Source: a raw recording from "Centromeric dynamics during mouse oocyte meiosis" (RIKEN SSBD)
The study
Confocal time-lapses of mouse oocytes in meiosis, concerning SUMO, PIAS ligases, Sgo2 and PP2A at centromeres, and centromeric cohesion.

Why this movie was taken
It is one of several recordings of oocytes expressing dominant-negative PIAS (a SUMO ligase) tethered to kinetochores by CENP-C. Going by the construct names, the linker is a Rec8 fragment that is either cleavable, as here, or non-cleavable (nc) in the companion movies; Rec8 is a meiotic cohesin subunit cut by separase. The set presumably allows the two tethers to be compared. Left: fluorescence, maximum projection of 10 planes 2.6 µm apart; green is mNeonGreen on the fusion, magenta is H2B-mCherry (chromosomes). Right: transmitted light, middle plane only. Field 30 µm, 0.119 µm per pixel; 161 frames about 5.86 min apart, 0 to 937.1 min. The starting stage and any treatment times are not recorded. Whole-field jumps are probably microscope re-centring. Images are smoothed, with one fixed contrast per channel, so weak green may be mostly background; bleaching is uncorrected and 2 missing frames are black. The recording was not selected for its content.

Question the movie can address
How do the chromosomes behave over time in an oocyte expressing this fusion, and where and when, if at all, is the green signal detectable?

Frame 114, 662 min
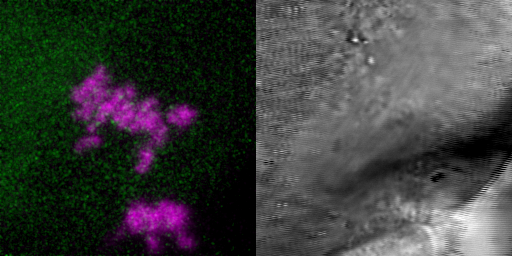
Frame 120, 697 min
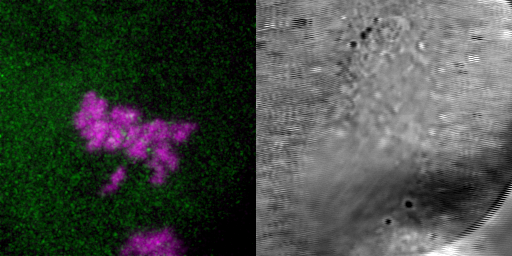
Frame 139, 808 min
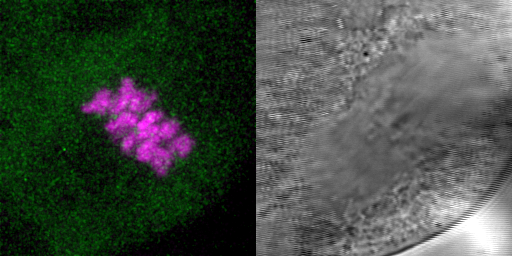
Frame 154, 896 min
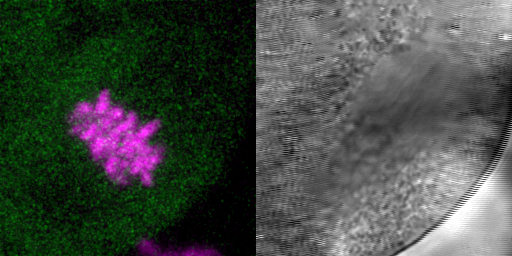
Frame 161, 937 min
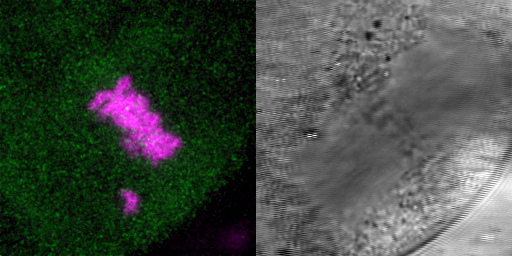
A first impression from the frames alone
Chromosomes repeatedly escape the metaphase II plate, late ones along the same route toward one pole. Frames show bodies off the plate at 715, 732, 773, 797 and 802 min, on either side. From 838 min they all leave toward the same pole: one near it at 855 to 861 min, an arm trailing that way at 908 min, and a body there at 937 min. A stable metaphase II plate normally holds linked sister pairs by balanced pulling. Inference: the shared late route suggests one faulty chromosome failing repeatedly. It could be a weakly attached sister pair or a single chromatid that cannot biorient, which would mean local loss of centromeric cohesion. At least one body is recaptured, and its size mildly favours a pair. Similar strays in cleavable and non-cleavable companions argue against linker cleavage as the cause, but not against an effect of kinetochore-tethered dominant-negative PIAS in general.

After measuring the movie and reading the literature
Chromosomes wander from an arrested egg's plate
In this one mouse egg, small chromosome bodies repeatedly leave the metaphase II plate, and at one point two are out at once in different places, so one faulty chromosome cannot explain everything; what the bodies are and why they leave is untested.

A mouse egg waits in metaphase II with sister pairs held at the spindle equator, and published live imaging finds them stable, within about 2 µm of it (PMC6680117). The decisive tests cannot be run here: no kinetochore counts, no unprojected stacks and no PIAS-free oocyte. Cause and identity are therefore untested.

What is seen, in one oocyte, is repeated escape. A chromosome body is at least 1 µm clear of the plate in 14 of 38 usable frames between 715 and 937 min, and in 13 to 16 when the threshold is varied. Maximum projection could create the small-gap cases, but it only hides depth, so bodies several micrometres clear of the plate are real separations.

The first reader's idea of one chromosome failing repeatedly is weakened. In f144-148 a round body lies to the left and a rod below, 62 to 78 degrees apart. Both are at least 1 µm clear in only two frames, yet both are plainly visible in all five. At 744 min bodies lie on opposite sides of the plate. This supports more than one unstable unit at about 70%, not certainty: the rod appears and vanishes within single frame intervals, almost without field shift, so its origin and return were not followed. The last body (931-937 min) shares the rod's rough direction and may be the same one. The rod lies over granular cytoplasm beside the spindle area, so movement to a pole is not shown.

Are they chromatids or pairs? Stray intensity, about 0.04 of the plate against about 0.07 in L29, hints at chromatids. Against this, isolated chromosomes in the same oocyte earlier fall in the same range, and green is too weak to count centromeres. It cannot be told.

Strays repeat in two of three testable companions: 0/34 frames (L30), 4/39 (L29) and 6/39 (non-cleavable L8). At a stricter threshold L8 reaches 15/39 against 16/38 here, so a special excess in this oocyte is not established. Neither PIAS nor tether cleavage can be blamed. Misalignment occurs in 15% of young fixed eggs (PMC5454377).

The nearest known result is pole-to-pole oscillation of single chromatids in Sycp3-null oocytes (PMC11442388). What remains new is only this instance. The likely source, Ding et al. 2018, was found as a citation and not read.

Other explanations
1) Single chromatids from local cohesion loss: about 40%; needs kinetochore counts, not possible (green on most strays near the surrounding ring). 2) Intact pairs with faulty attachment: about 40%; sizes compatible, attachment untested. 3) One faulty unit repeatedly (first reader): about 12% as the sole cause; against, simultaneous bodies in f144-148 and f128; for, the rod and the last body share a rough direction. 4) Projection or tilt: about 5% for the far bodies; it could make the small-gap events (f127, 135, 140, 144 fragment, 150). 5) Rod is a polar-body or previously lost chromosome, not from the plate: about 15%; its sudden appearance 8 µm out leaves this open, and if true the two-body argument weakens, leaving mainly f128. Position argues against: the polar body is seen separately at lower right. 6) Imaging or injection stress, or ordinary variation: not excluded, about 25% as contributor. Rivals overlap, so percentages do not sum to 100.

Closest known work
Nearest opened: PMC11442388 (opened): live Sycp3-null mouse oocytes; single chromatids at metaphase II oscillate between poles or stay in the plate. Same: bodies leave the plate during arrest. Different: identity known there, unknown here; no PIAS tether. Left as new: only an instance in this construct, without control. PMC6680117 (opened): metaphase II chromosomes stable, mean maximum about 1.9 µm from the equator. PMC5454377 (opened): misalignment in 15% of young and 45% of old fixed MII oocytes, so a baseline exists. PMC12436617 (opened): cites Ding 2018. PMC3149067 (abstract only): chromatid scattering in prolonged somatic metaphase. PMC11496499 (abstract only): Aurora-B SUMO-site mutation disturbs alignment in oocytes.

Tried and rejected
Sizing by H2B intensity: overlapping ranges, rejected; smaller L8 strays (0.019-0.034) exist too. FWHM: no separation. Centromere counting in green: too weak; the round body is mildly brighter than its ring (57/44 at f145, 55/45 at f149), other strays mostly equal. Plate-intensity mass balance: falls 2797 to 2330-2429 at f143-146, but also falls at f158-159 with no stray. Claim that this oocyte clearly exceeds its companions: withdrawn, because the excess over L8 nearly vanishes at a higher threshold. Cleavable versus non-cleavable: one usable non-cleavable oocyte, no inference. DIC registration of the field around the rod's appearance and loss: small shifts, but not validated on a known re-centring jump.

